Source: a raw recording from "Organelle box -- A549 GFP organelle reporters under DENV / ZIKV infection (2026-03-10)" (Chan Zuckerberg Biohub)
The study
Live A549 human lung adenocarcinoma cells, each well carrying one GFP-tagged organelle marker (NPM1, H2BC21, ACTB, SLC3A2 or G3BP1), were imaged in 3D every 6 h on a spinning-disk confocal in two uninfected wells, one Dengue-infected and one Zika-infected well per marker.

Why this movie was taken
It is one field of an uninfected control well (B4), a baseline for infected wells with the same marker. Left: GFP-tagged SLC3A2, a plasma-membrane marker. Right: label-free phase reconstructed from brightfield, one plane of the same field. Four frames, at 0, 6, 12 and 18 h after the first; the archive says only that filming began a few hours after virus was added to the infected wells. 0.353 µm per pixel, about 210 µm across each panel. GFP is a maximum projection that may not span the cells' whole depth, shown at fixed contrast with gamma 0.7; the brightest parts can saturate. No correction for bleaching, drift or focus was added. Cells can move, divide or detach unseen between frames. No nuclear or infection channel is shown. The field was not chosen for what it shows and may be uneventful.

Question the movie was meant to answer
Without virus, what happens over 18 h to the cells' number, shape and arrangement and to the SLC3A2 signal, if anything?

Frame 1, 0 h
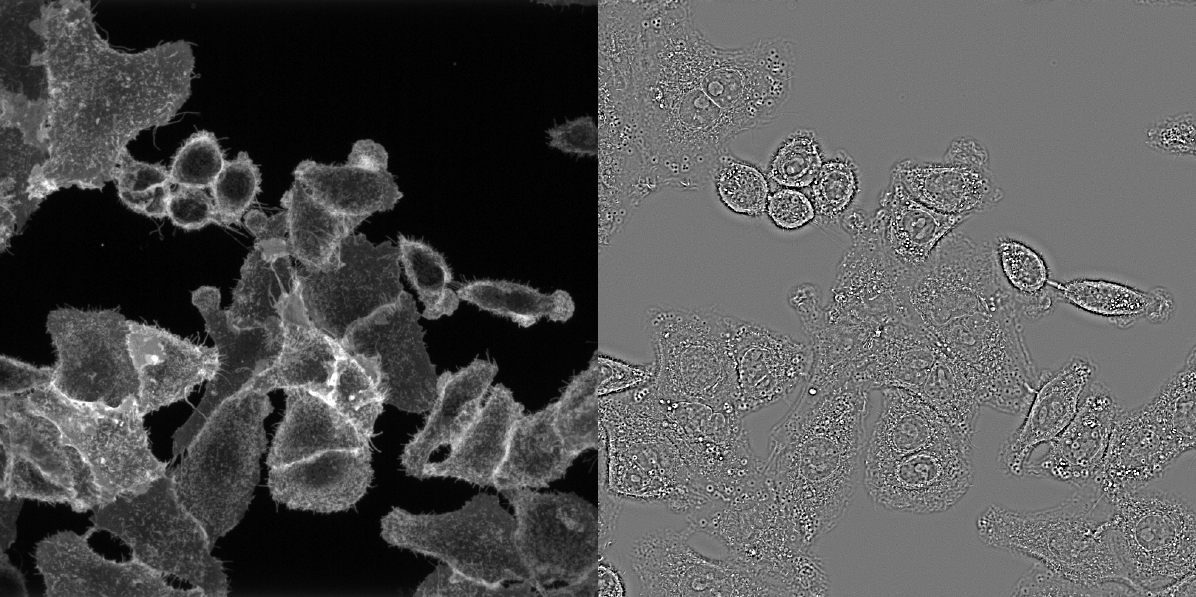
These A549 cells are growing as a sub-confluent epithelial sheet, in islands with open substrate between them and no virus, so the field shows what the membrane marker does on its own. SLC3A2 (CD98 heavy chain) is known to escort amino-acid exchangers such as LAT1 to the cell surface and to bind β-integrins, linking nutrient uptake to adhesion (PMC10562705, PMC3879186). Its GFP tag therefore outlines the plasma membrane and follows every fold of it.

Here SLC3A2 covers whole cell surfaces, with short bristles and specks that are probably microvilli, and finer filopodia or retraction fibres at free edges. Contacts stand out as bright lines, as between the large paired central cells, and are brightest where two smaller cells meet each other just above that pair. Most likely two membranes stand upright there and add up in projection; local enrichment is also possible. Broad, thin cells look dim, while compact ones have bright rims, so height and folding as well as expression probably shape the signal.

Phase shows intact nuclei with nucleoli in many spread cells. A cluster of four rounded cells and two spindle cells joined by a thin strand are less spread; they could be recent daughters or weakly attached cells, and one frame cannot say. The coming 18 h test whether cells divide, spread or close the gaps, and whether surface SLC3A2 holds steady.

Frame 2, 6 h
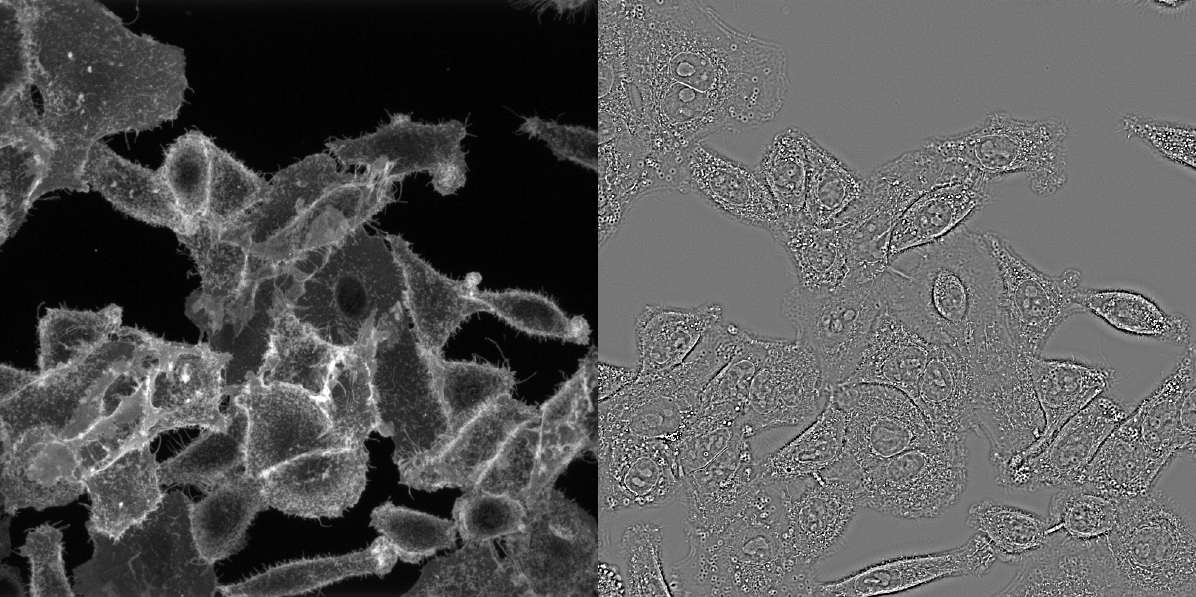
The less-spread cells have been flattening and joining the sheet, so their rounding at 0 h was a temporary state and they were not dying. Where the four-cell cluster sat, elongated and polygonal cells now bridge the upper-left island to the centre. One of the two spindle cells has apparently become a broad triangular cell bordering its neighbours, while the other stays slender and connected. Integrin-based adhesion and actin-driven protrusion probably power this, and the cells now cover about 65% of the field, up from 57%.

Cells have probably also divided. Beside the large central pair, where one elongated cell with a single nucleus lay at 0 h, two smaller cells now lie end to end, each with its own nucleus, and phase shows a short straight bar in the cleft between them, as a late cytokinetic bridge would appear. At the lower edge two more compact cells, roughly where one broad cell had been, are joined by a similar bar. Cleavage itself fell between frames, so both remain probable rather than observed.

The sheet is rearranging too: thin lamellae overlap in smooth patches, and fibres span cell borders. SLC3A2 stays at the surface with no clear overall change in brightness. The new dark oval over a central nucleus may mean the membrane there has risen beyond the projected depth, not that marker was lost.

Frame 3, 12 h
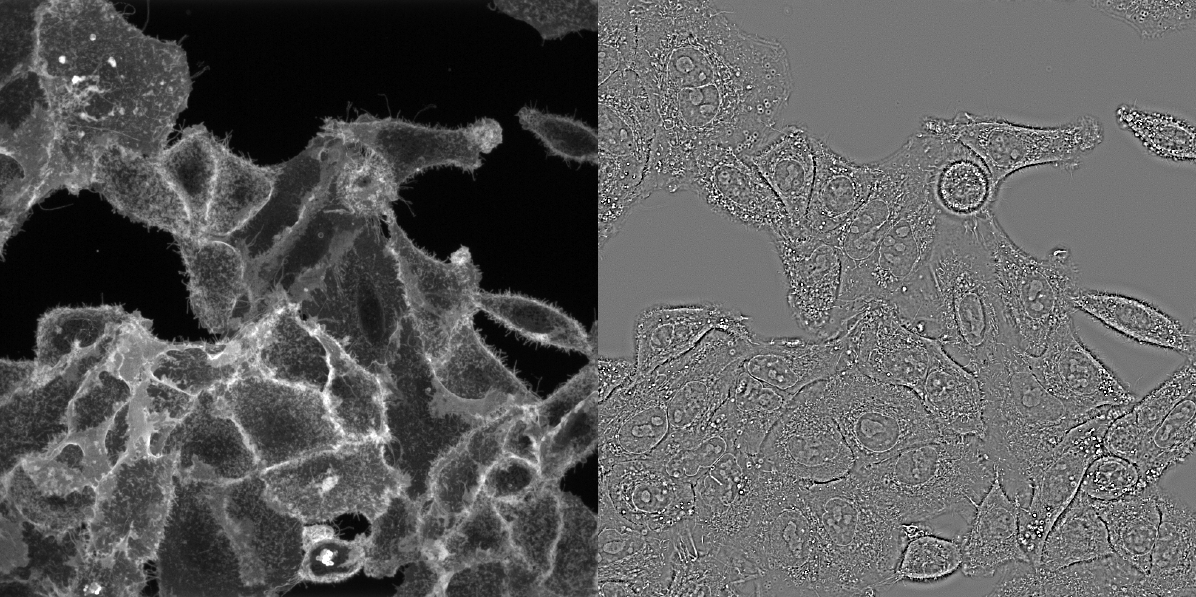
The lower cells have closed ranks into a nearly continuous epithelial sheet: gaps around the large central pair have mostly filled, and these cells now meet neighbours along straight, bright SLC3A2 borders. Spreading and lamellar overlap probably brought the membranes together, with adhesion and cortical tension straightening the contacts. Cells now cover about 72% of the field, but the large gap above stays open, so full closure is local.

Beside the upper free edge, where a compact elongated cell lay, phase now shows a round, refractile cell about 18 µm across without a clear nucleus. Mitotic rounding is the likeliest reading, though detachment or death is possible. SLC3A2 covers it as a dense, bristly coat, consistent with spare membrane folding up as a cell rounds; the small dim centre may reflect a top lying beyond the projection. Neither suspected cytokinetic bridge is identifiable any longer, and daughters cannot be matched confidently.

SLC3A2 remains mainly on surfaces and borders. The brightest patch in the field lies within the outline of a compact, poorly spread cell beside the last lower hole, with another on the lower cell of the central pair; these could be ruffles, internalised membrane or debris. The dark oval persists and narrows with its nucleus, from about 14 by 9 µm to 21 by 7 µm, supporting a geometric cause rather than marker loss.

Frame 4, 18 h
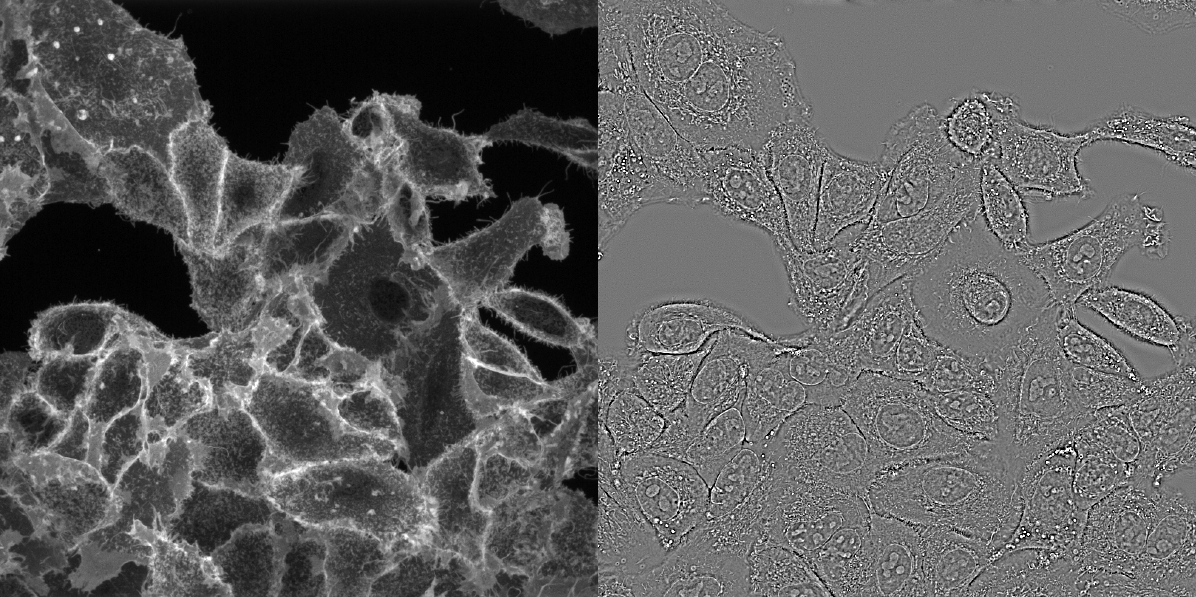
Several cells have probably divided since 12 h. Two compact cells now lie where the round cell sat at the upper edge, one rounded and one spindle-shaped with a visible nucleus, both outlined by SLC3A2. Just above the large central pair, the two neighbours that each held one nucleus until 12 h have given way to four smaller cells with four mostly smaller nuclei, separated by new SLC3A2 borders; that would be two more divisions, unless cells moved in. By the right-hand gap, two slender cells share a new bright contact where one triangular cell seemed to lie, possibly another. Division fits better than death or detachment, although no cleavage was caught.

The sheet stays motile as it fills, now covering about 78% of the field. The upper-edge cell has drawn in its long, bright-tipped arm and now touches a spindle cell across the gap, while a neighbour extends a broad arm tipped by a probable ruffle. The lower hole has closed, but the larger gaps remain.

The dim central cell has spread from elongated to broad and round; its dark SLC3A2 area rounds with its nucleus, again favouring geometry over marker loss. Some bright patches have gone or broken into small spots, so they were transient. Without virus, SLC3A2 remains at the surface over 18 h with no overall loss: mean signal per covered area ends about 11% higher, a rise that crowding and overlap could explain.

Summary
These A549 cells form a motile epithelial sheet: they spread, pull neighbours into contact and probably divide repeatedly, while SLC3A2 (CD98 heavy chain) stays mainly at the plasma membrane. Elsewhere this protein is known to link amino-acid transport to integrin adhesion (PMC10562705, PMC3879186), but neither function was measured here. At 0 h, islands were separated by open substrate, and a four-cell cluster and two linked spindle cells were poorly spread. By 6 h, elongated and polygonal cells occupied the cluster's place, joining the upper-left island to the centre, and an elongated cell beside the large central pair had probably divided, leaving two smaller cells with a bridge-like bar between them. By 12 h, the lower cells had packed into a nearly continuous sheet with straight, SLC3A2-rich borders, while a cell at the upper edge had rounded, probably for mitosis. By 18 h, two compact cells lay there, and two neighbours above the central pair had become four smaller cells. The lower hole had closed, a dim central cell had spread broadly, and larger gaps remained. Integrin adhesion, actin protrusion and cortical tension probably drove the spreading and packing.

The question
The movie answers partly. Shape and arrangement are clear: cells spread between 0 and 6 h, packed into a nearly continuous lower sheet by 12 h, and remained mobile at 18 h, with the left and upper gaps still open. The covered share of the field rose from about 57% to 65, 72 and 78%. Cell number very probably rose: a rough count by eye goes from about 35 to about 50, and several places show one cell replaced by two smaller ones. No cleavage was caught, and overlap and movement across the field edge prevent an exact count. SLC3A2 remained on surfaces and borders in all four frames. Its mean signal per covered area did not fall; it ended about 11% higher, and two other uninfected fields, one from the same well and one from another, also ended higher (about 12 to 18%). Crowding and overlapping membranes could produce this, so it is not evidence of more expression. One field gives a baseline, not its variability.

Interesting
1. The large upper-left cell keeps two adjacent nuclei in all frames, with no SLC3A2 border between them. It is probably binucleate, through failed cytokinesis or fusion; confidence is moderate to high. A DNA stain, z-sections and longer tracking would test this.

2. That cell gains bright SLC3A2 spots, sparse at 6 h, larger at 12 h and more compact and rounded at 18 h, while patches elsewhere disappear or break up. They could be endosomes or macropinosomes storing internalised membrane, or surface debris. Confidence is low; dextran uptake, EEA1 or LAMP1 labelling and z-sections would distinguish these.

3. A cell by the right-hand gap carries a bright SLC3A2 knob at 6 and 12 h, and a similar knob tips a broad arm there at 18 h; the spindle cell it probably came from already had a bright lobe at 0 h. If this is one cell, the knob could be a persistent ruffle or a retracting tail; confidence is low to moderate. Minute-scale imaging with an actin marker would show its direction, and Rac or myosin inhibition its cause.

